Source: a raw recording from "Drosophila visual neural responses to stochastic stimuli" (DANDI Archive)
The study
The authors alter ion channel expression in single cell types of the fruit fly motion-detection circuit and image neurons in the optic lobe of living flies viewing visual stimuli. T4 (light edges) and T5 (dark edges) are direction-selective cells that compare signals from neighbouring points in space; the amacrine cell CT1 is one of the inhibitory inputs to T4.

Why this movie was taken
It is one of many recordings, collected to compare manipulated flies with genetic controls. This female carries RNAi against the calcium channel cacophony in CT1. T4 and T5 express GCaMP6f (brighter when calcium rises), imaged by two-photon at 930 nm. Left: fluorescence at fixed contrast. Right: dF/F against each pixel's 25th percentile in the clip, from -39.1% (black) to +501.4% (white), dim pixels damped. The clip is the first 780 of 12762 raw frames, 4 averaged per frame: 195 frames, 0 to 59.69 s, assuming 13 Hz (the series header says 3 Hz, taken as an error). Stimulus content and times, and scale, are not stored. Frames appear already motion-corrected, so black margins and jumps can occur; bleaching is uncorrected. Horizontal stripes or uniform flicker are probably stray stimulus light. The clip may be uneventful.

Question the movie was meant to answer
How does calcium in T4 and T5 cells change over time during a visual stimulus session when cacophony is targeted by RNAi in CT1, and where in the field?

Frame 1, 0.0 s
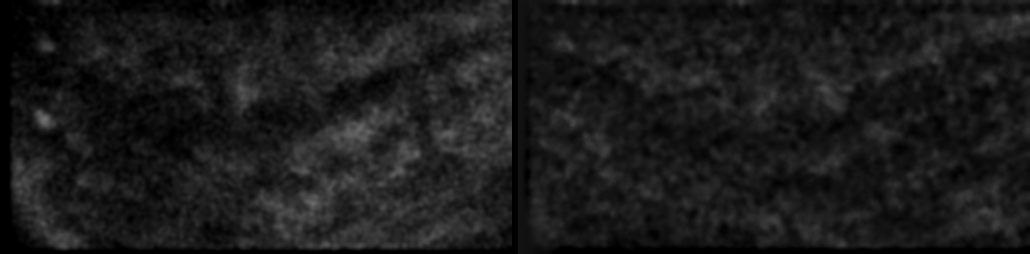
T4 and T5 cells are the first direction-selective neurons in the fly's motion pathway. From other work, T4 dendrites lie in medulla layer 10 and T5 dendrites in lobula layer 1, and their axons sort into four lobula plate layers, one per preferred direction. Each dendrite combines excitation and inhibition from neighbouring points in space, so motion one way depolarizes the cell and opens its calcium channels, which GCaMP6f reports.

CT1, a single wide-field GABAergic amacrine cell per optic lobe, supplies some of that inhibition through column-sized, nearly independent terminals. Cacophony is the Cav2-type channel that triggers transmitter release, so its knockdown should weaken CT1's output, perhaps leaving T4 and T5 less selective or more excitable. One fly without its control cannot show that.

At the outset the T4/T5 arbors are near resting calcium. Faint GCaMP6f fluorescence fills oblique bands of neuropil, divided by a darker lane probably holding few labelled processes; I cannot assign the bands to particular layers. A few brighter spots at one edge may be cell bodies or thick neurites. The dF/F map is almost uniformly low, and its weak mottling, also seen in the close-up, looks more like photon noise than responding columns.

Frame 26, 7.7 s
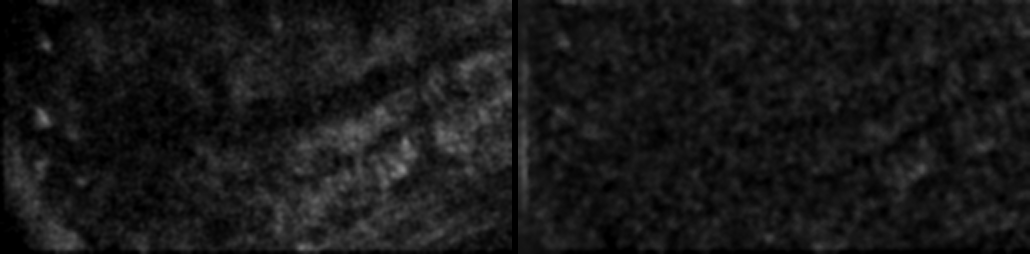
The T4/T5 population gives a brief, weak rise as the clip opens and then sinks toward rest over about five seconds. At 0.3 s the bands on both sides of the dark lane, and fine processes deeper in the neuropil, brighten together, and mean dF/F peaks. By 1.2 s the rise is restricted to the bands on the far side of the lane, with two compact foci in the fluorescence. It keeps shrinking to its lowest level near 6 s. At 7.7 s one of the foci returns weakly, in a finely striated patch of neuropil.

Other flies on the same schedule, controls included, show the same early rise and decline, so it is probably a shared response to the start of the recording or of the stimulus display. Calcium clearance, GCaMP6f's off-rate and adaptation upstream could all contribute to the decline. The spots at the opposite edge nearly hold their places and brightness, arguing against tissue displacement as the main cause.

The opening map is raised relative to 6.5 s, so its mottling included weak activity as well as noise.

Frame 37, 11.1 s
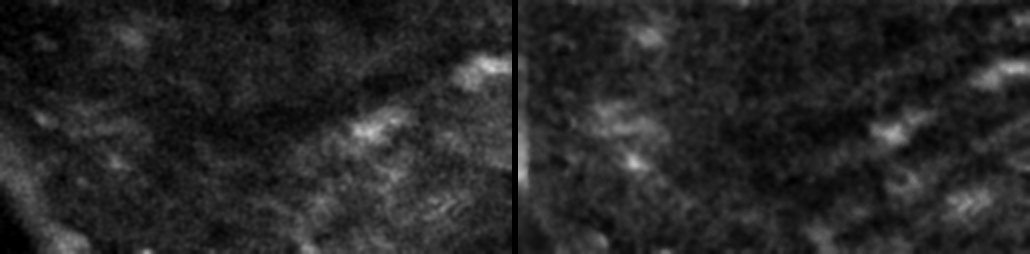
The T4/T5 population starts a strong, stimulus-timed response that passes from one neuropil band to another. A compact cluster of arbors in the striated patch, the site of the weak return at 7.7 s, rises from 8.0 s, peaks at 8.6 to 8.9 s and largely decays by 9.8 s. As it fades, two separate stretches of the band bordering the dark lane rise together and remain bright through 11.1 s; fine striated processes deeper in the neuropil join by 10.5 s.

From about 8 s the darkest, barely labelled tissue also brightens slightly and steadily, probably stray light from a screen growing brighter. Other flies, controls included, begin responding at almost the same time, so spontaneous activity is an unlikely source. A changing stimulus position or direction would recruit different columns or layers in turn, as seen here.

By 11.1 s new patches light up in the sparsely labelled tissue near the edge, reaching about 250% dF/F. Landmarks are somewhat blurred in that frame, so movement may shape the patches, but new calcium entry at this end of the neuropil is probable. None of this isolates an effect of cacophony loss in CT1.

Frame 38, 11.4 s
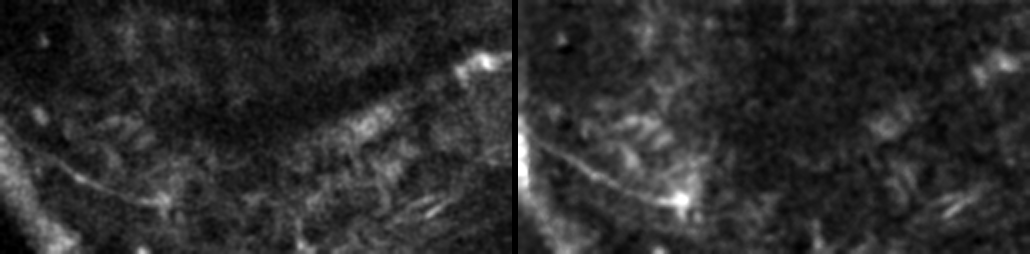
A wave of T4/T5 activity is starting near the tissue edge and moving into the neuropil, as an edge crossing neighbouring receptive fields would produce. The patches lit at 11.1 s remain high, and activity now also reaches the next site inward, where a node with short branches jumps from about 90% to 440% dF/F in 0.3 s. A thin, beaded neurite running from the tissue edge to this node becomes visible at the same moment, probably because calcium fills a fibre too dim to see at rest. The tissue edge brightens along its length as well.

The bands, dark lane and edge spots keep nearly their usual layout, so a change of focal plane explains little of this, though small displacement remains. Other flies, including controls, show activity sweeping through the neuropil at about this time, which ties it to the shared visual stimulus. A neurite joining edge tissue to an inner arbor would fit an axon linking a dendritic layer to its terminal, but that identity is a guess.

The two stretches bordering the lane weaken slightly as the wave begins.

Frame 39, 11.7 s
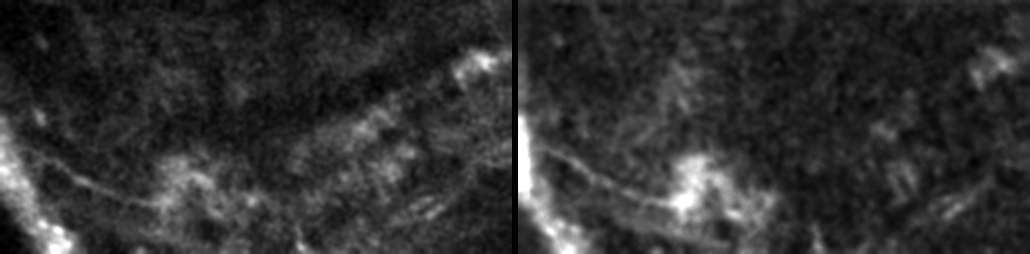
The T4/T5 wave moves deeper, and the arbor at the end of the neurite is now strongly active. The node broadens into a dense, lobed plexus arching over a dark gap and descending on its far side, at about 470% dF/F. The patches nearest the tissue edge, lit 0.3 s earlier, fall from about 230% to 110%. Gain ahead and loss behind, in order of position, are what an edge passing over a retinotopic map would cause; in other work, T4/T5 axon terminals form such maps of motion in the lobula plate (PMC5047565).

The fibre leading to the plexus stays visible, and the strip of tissue at the edge reaches its brightest so far, several times its resting fluorescence. Edge strip, fibre and plexus active together would suit dendrites, axons and terminals of the same cells, though they cannot be traced cell by cell. The dark lane and bordering bands remain recognizable, so movement is at most a contributor. The plexus probably combines branches of several neighbouring columns.

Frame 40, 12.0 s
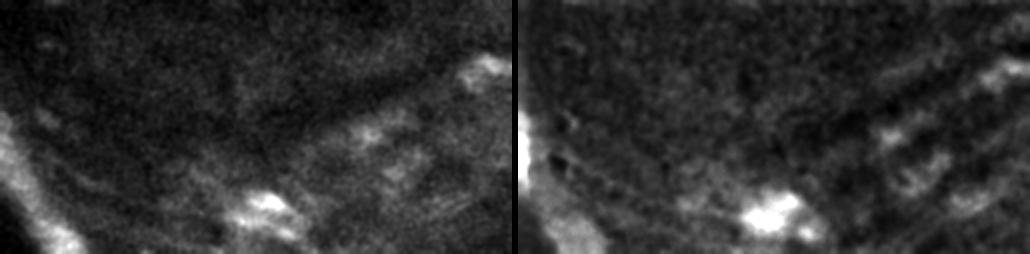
The T4/T5 wave leaves the first plexus and enters the next group of arbors. In about 0.3 s the plexus falls from roughly 470% to 160% dF/F and the beaded neurite dims, while a compact cluster just beyond the plexus's far arm climbs from about 130% to the top of the display range. The fall to a third in one step is fast but plausible for GCaMP6f once calcium entry stops: half-decay is about 0.3 s in mammalian dendrites, judging from a comparison of indicators (PMC5138832). A residual glow where the plexus was also fits clearance.

Across the same interval the tissue-edge strip starts to dim at its upper end but stays bright lower down, as if it too were being crossed in order.

The bordering band and deeper processes turn into streaks flanked by darker strips, and landmarks match their resting layout less well, so a small displacement of the tissue overlaps this step. It can explain the streaks, but not a cluster appearing at the next position along the path. CT1's contribution cannot be read from this.

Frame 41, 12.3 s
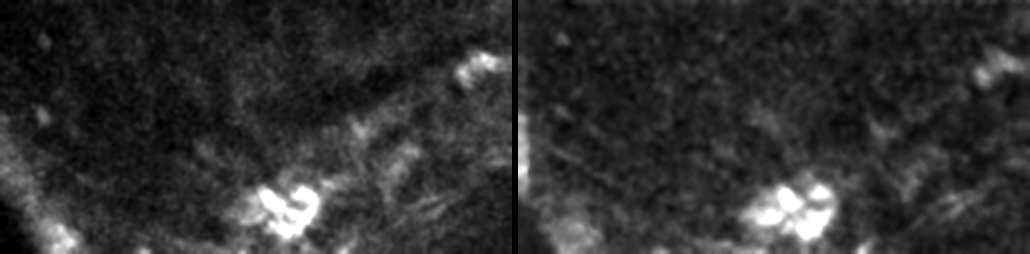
The T4/T5 wave advances along the row of arbors, recruiting new terminals on its leading side. The two or three blobs of 12.0 s become four or five swollen lobes, with the additions lying away from the tissue edge and curling around a darker gap. Sites at the leading side rise from about 60% to more than 400% dF/F in 0.3 s, while the first plexus behind has dropped to about 80%. The bright cluster's outline changes because the set of active columns changes: lobes light up in turn at fixed places.

Lobes joined this way look like varicosities or terminal arbors, though that identity is a guess. The edge spots, lane and bands are again well matched to their resting layout, so the brain has not moved far while this happens. The tissue-edge strip dims, as expected if the edge has passed most of the columns represented there.

The bordering stretch far along the lane stays raised, so more than one T4/T5 group is active. A single knockdown fly cannot show what weakened CT1 inhibition adds.

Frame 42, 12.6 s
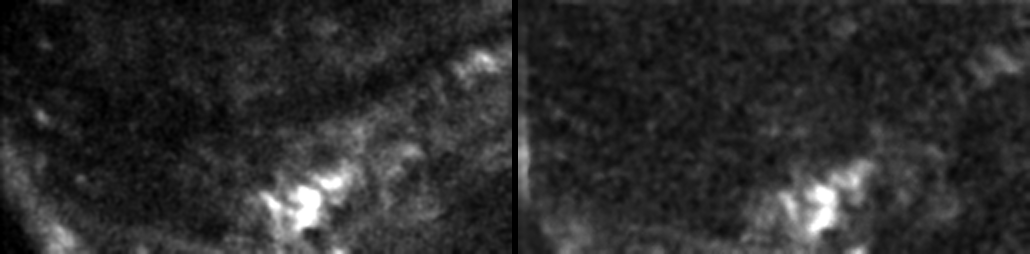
The T4/T5 wave reaches the striated neuropil, where it continues along the band. The first lobes of the cluster fade from about 460% to 170% dF/F, two very bright lobes mark the current front, and a stepped row of moderately raised swellings beyond them rises, from about 100% to 270% at its far end. Loss at the rear and gain at the front continue the order seen since 11.1 s, so the active zone has now travelled from near the tissue edge into the striated band within about 1.5 s.

A row of separate swellings fits terminals or branches of several neighbouring columns being driven in turn. Their brightening at fixed spots while the lane and edge spots hold still favours real calcium entry over a tilting focal plane.

The distant bordering stretch weakens somewhat in dF/F, which could be clearance or a passing change in drive. The direction in which the visual edge moves, and the layer these terminals occupy, cannot be told from one sweep.

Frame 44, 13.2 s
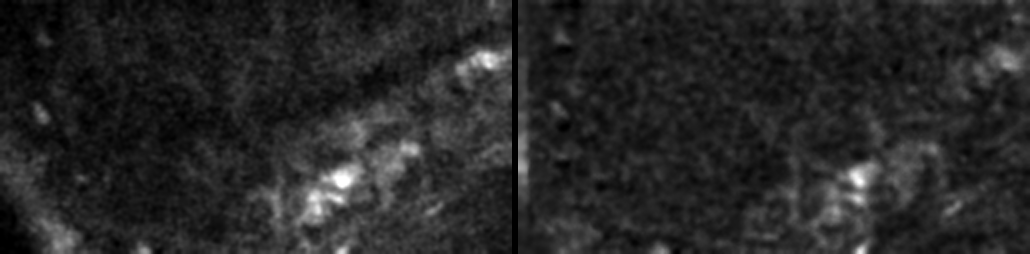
The T4/T5 wave comes to rest in the striated band, leaving a small group of terminals active where it ended. The two bright lobes of 12.6 s sink into a diffuse haze by 12.9 s, and the next site peaks at about 400% dF/F. There, two compact foci hold nearly the same position and stay near 350% at 13.2 s. The decline behind the front is graded, from about 490% to 210% to 130% in successive 0.3 s steps, as expected for calcium clearance plus GCaMP6f's off-rate.

The foci last longer than any site along the path so far. Columns at this point may still be driven, for example if the edge stops, slows or leaves a lasting brightness behind it, or these terminals may clear calcium more slowly. Stray light in the darkest tissue remains above its level before 8 s, which suits a screen that has stayed brighter.

The distant bordering stretch is still raised at 12.9 s. Small edge spots sit beside sub-baseline ones at 13.2 s, so a little displacement remains, but it does not explain the ordered sequence.

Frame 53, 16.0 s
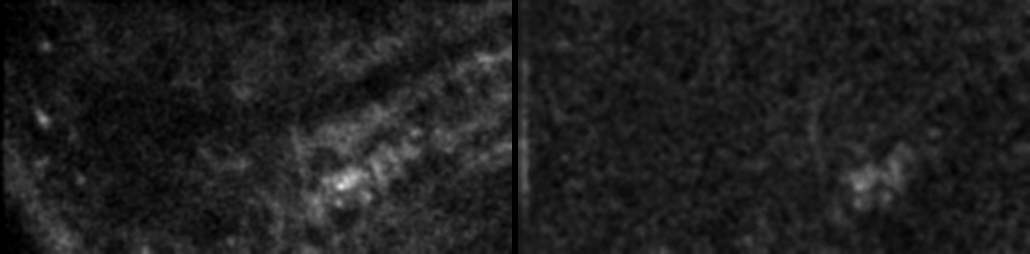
The T4/T5 arbors keep a sustained calcium rise at the place where the sweep ended, while a second band bordering the dark lane briefly fills in. Two stretches of that band had already been active for several seconds; between 13.5 and 14.5 s the gap between them lights up as a regular chain of beads. Repeated beads fit columnar T4/T5 processes. They come on nearly together, so a spread in one direction is not established.

The chain is nearly gone at 14.8 s as the neuropil blurs, and the frame margin also shifts around then, so movement probably hastened its loss.

The persistent foci in the striated band stay at the same site, brighten again to a peak at 15.1 s, and then fade in place to a modest level by 16.0 s. A fibre appears near the tissue edge at the peak, so focus may add to it. Fixed position and slow decline over about three seconds suggest continued drive or slow calcium clearance, since single sites along the sweep emptied within a second. CT1's role remains unresolved.

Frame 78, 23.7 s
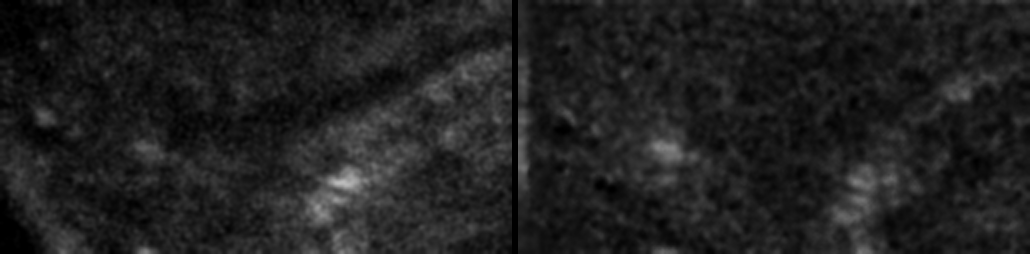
The T4/T5 arbors hold weak, local activity for several seconds, and then a second sweep begins near the tissue edge. The lobes in the striated band are weak by 17.2 s, and a pair of foci rises modestly at the same site at 18.5 s. At 19.7 s streaks flanked by darker strips and displaced edge spots show real movement; the foci are bright again at 20.0 s with the layout restored, so this site is repeatedly or continuously driven. At 22.5 s two small foci stand out farther along the striated row.

At 23.1 s the striped lobes at the old site brighten to about 230% dF/F and a faint process lights near the edge. At 23.4 s a compact patch in the sparsely labelled tissue jumps from baseline to about 270%, and it is already fading at 23.7 s. Landmarks are well matched at 23.4 s, so this is probably calcium entry, as at the start of the sweep at 11.1 s. Other flies, controls included, respond at the same time.

Stray light is declining now, whereas it rose before the first sweep, so the moving edge is probably dark.

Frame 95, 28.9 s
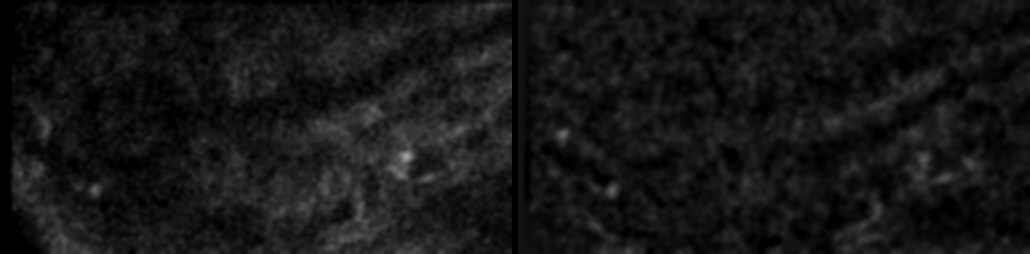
A second wave of T4/T5 activity crosses the neuropil in the same direction as the first and ends in a strong, lasting local rise. The patch lit at 23.4 s is replaced by a cluster farther inward at 24.0 s, at about 350% dF/F, which merges with the striated band by 24.6 s. By 25.5 s only a compact, beaded strip running across the band stays bright, near 380%.

The tissue-edge strip, which flared during the first wave, barely responds. Stray light falls from about 21 to 26 s, as if a dark edge were closing the screen. If the strip holds T4 dendrites, silence there while terminals respond would fit a T5-driven wave, since T4 prefers light edges and T5 dark ones. That assignment is an inference.

The strip of terminals holds its place, falling to about 200% by 28.0 s. Persistence at one site favours real activity in one or a few columns, fading by clearance once drive ends.

The near-complete loss at 28.9 s coincides with displaced edge spots and sub-baseline strips, so movement probably hastened it. CT1's contribution remains untested.

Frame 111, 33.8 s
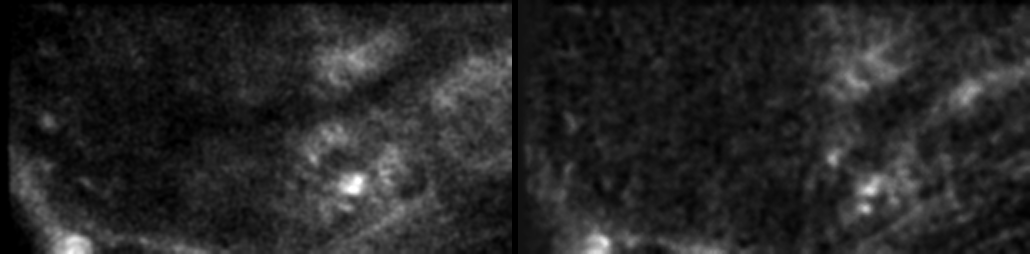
The T4/T5 arbors spend about three seconds near resting calcium and then begin a new, broad response. A weak patch remains at the site of the earlier beaded strip at 29.8 s and is gone by 30.5 s. The map stays almost flat through 32.3 s, so these neurons are not continuously driven despite the intended loss of cacophony in CT1. Control flies are quiet at the same time, so the pause belongs to the stimulus schedule.

At 32.9 s, streaks alternating with sub-baseline strips show the tissue briefly shifting. From 33.2 s the tissue edge and a thin process along it brighten. By 33.8 s lobes around a dark gap, a stretch of the bordering band and a diffuse patch on the lane's opposite side are all active. Stray light is rising again, as it did before the first sweep, so a light edge has probably entered the screen.

Activity now starts in the neuropil farthest from the sparsely labelled tissue, the opposite end from the earlier sweeps. Landmarks are still imperfectly matched at 33.8 s, so some displacement overlaps this onset.

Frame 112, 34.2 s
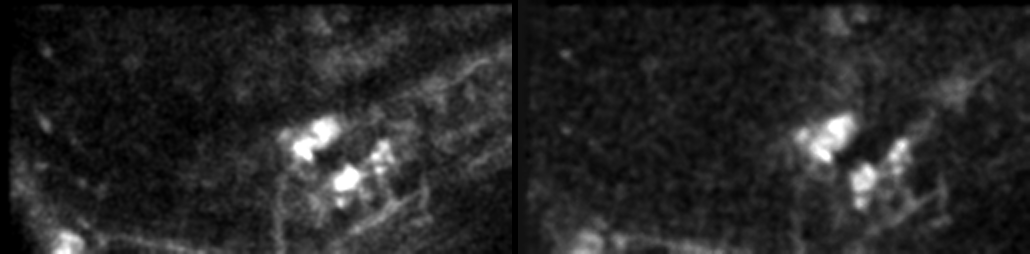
A third T4/T5 wave is gathering, and a group of terminals on the lane side of the dark gap becomes intensely active. Within about 0.3 s these swollen lobes climb from about 80% to 480% dF/F. The lobes across the gap, at the site where the first sweep had ended, sharpen into a compact blob and a beaded branch at about 400%. Thin fibres appear below both groups, and the diffuse patch across the lane falls from about 120% to 30%.

The edge spots and dark lane are well matched to their resting layout, so calcium entry explains this better than a new focal plane. The lobes nearer the lane were nearly silent during the first two sweeps, which ran on the other side of the gap. This suggests a separate set of T4/T5 terminals, perhaps in a neighbouring lobula plate layer. In other work, the lobula plate layers hold T4/T5 terminals with different preferred directions (PMC5582866), so a stimulus moving another way would recruit a different band. CT1's part in this selectivity cannot be judged here.

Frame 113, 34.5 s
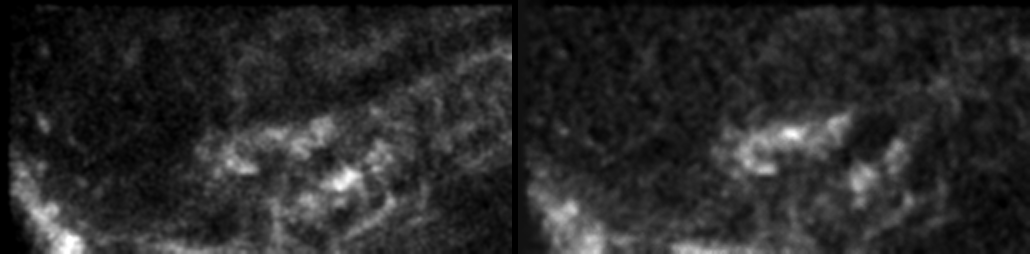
The third T4/T5 wave travels toward the tissue edge, opposite to the first two. The bright lobes beside the dark gap fall from about 480% to 230% dF/F, while an arched, lobed process lights up on their edge side, with one swelling midway rising from about 150% to 370% and a hooked end just beginning to respond. Loss behind and gain ahead, in sequence along the band, again fit an edge crossing neighbouring receptive fields, now in reverse.

The path lies nearer the dark lane than that of the earlier sweeps. Opposite travel through a different band is what terminals sorted by preferred direction would give, though the layers remain unassigned.

The tissue edge brightens along its length, as it did in the first sweep. With stray light rising in both, this supports a light edge driving T4 dendrites or other T4 processes there. The blob and branch across the gap dim but keep their places, as clearance would predict. Nothing here bears on CT1.

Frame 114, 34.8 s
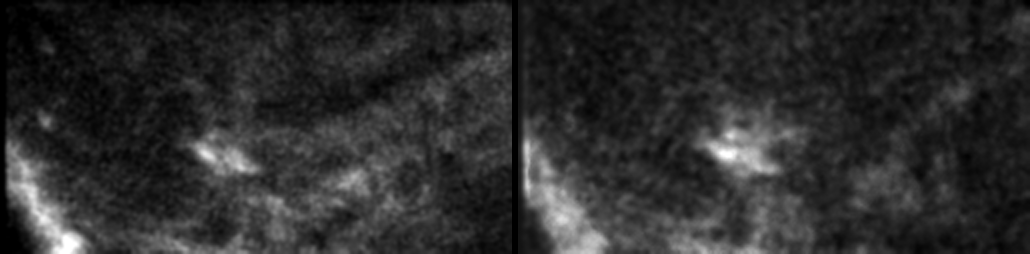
The third T4/T5 wave moves on toward the tissue edge, so the arbors it has just passed go quiet and the next ones fire. The midway swelling drops from about 370% to 160% dF/F, and a compact, tapered body with a few short lobes, where the hooked end had begun to respond, jumps from about 130% to 420%. The front has shifted by a similar distance in each 0.3 s step since 34.2 s, which suits a stimulus edge of steady speed.

The tissue-edge strip forms a continuous bright band, brightest in its lower part. If it contains T4 dendrites, they too are being crossed in order.

The blob and beaded branch across the gap lose most of their sharpness and dF/F, and the surrounding neuropil softens, so a slight change of focus may accompany this step. The edge spots and lane nevertheless stay in place. The tapered body may be where branches of neighbouring terminals converge, but no connecting fibre is clear. The sequence cannot be linked to CT1 without a comparison.

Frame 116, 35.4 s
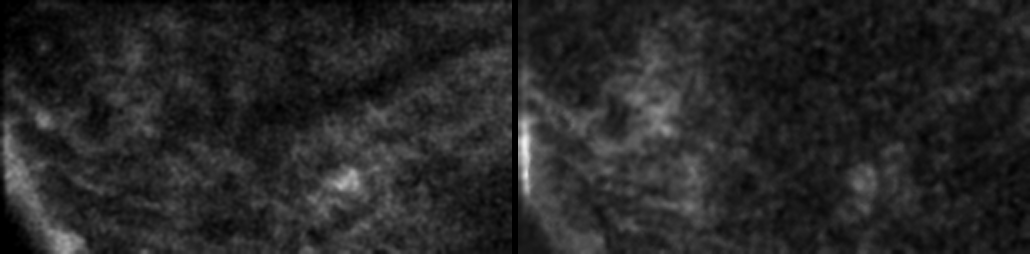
The third T4/T5 wave passes through the sparsely labelled tissue near the edge, reaching the region where the first sweep began. The tapered body falls from about 420% to 170% dF/F at 35.1 s and 70% at 35.4 s. Meanwhile arbors closer to the edge rise to about 200% and finer branches beyond them to about 130%, so by 35.4 s a diffuse, lobed patch surrounds a dark gap there. The thin fibres that appear at 35.1 s are probably axons or fine branches filling with calcium.

Along the tissue-edge strip the brightness peak moves from the lower part at 34.8 s to the upper part at 35.4 s. Strip and inner arbors are therefore swept in parallel, as two retinotopic maps of the same visual edge would be.

In the striated band, the compact focus where the first sweep ended stays near 150% through both steps. It may be receiving continued drive, as it did after that sweep. The distant bordering stretch stays weak, and there is no general rise of the kind a loss of inhibition everywhere might give.

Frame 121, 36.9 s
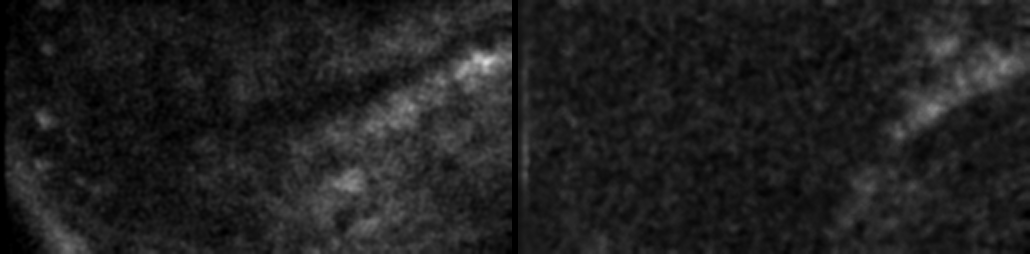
The third T4/T5 sweep ends, and a different set of arbors bordering the dark lane then begins to rise. At 35.7 s activity survives only as thin fibres and a fine vertical band in the sparsely labelled tissue, at about 180% dF/F, and it has largely gone by 36.3 s. The sweep thus crossed the neuropil in roughly two seconds.

At 36.0 s edge spots sit beside sub-baseline pits and streaks line the lane. This is real displacement, so the paired bright foci in the striated band are suspect in that frame.

By 36.6 s most of the map is flat and only the distant end of the bordering stretch is raised. By 36.9 s the rise extends along the band toward the striated site, with a patch across the lane, while the edge spots keep their places. Neighbouring columns may be recruited in turn, although two frames and slight blurring leave the order uncertain.

The compact focus in the striated band stays visible in fluorescence as its dF/F falls, so calcium is probably clearing there. CT1's role remains untested.

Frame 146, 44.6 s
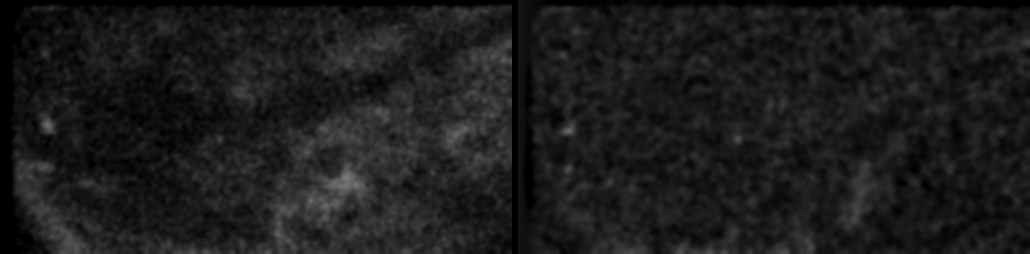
The T4/T5 arbors beside the dark lane probably produce a strong local calcium rise that decays over several seconds, leaving the population near rest. By 38.2 s the broad rise along the band has given way to one very bright focus with smaller lobes beside it, while the edge spots hold their places. A deeper fibre also appears, so a change of plane may add to the peak.

At 39.4 s, beaded patches cross the band beside sub-baseline pits at the edge, indicating movement. When the striated layout returns, a weak remnant persists at the bright focus through 42.2 s and is gone by 43.4 s. That fits calcium clearance in one or a few columns.

At 44.6 s the compact focus of 36.9 s is prominent again in fluorescence with only weak dF/F, so a similar plane has probably returned. The bordering band is now flat, modestly supporting real activity there at 36.9 s. CT1's role remains untested.

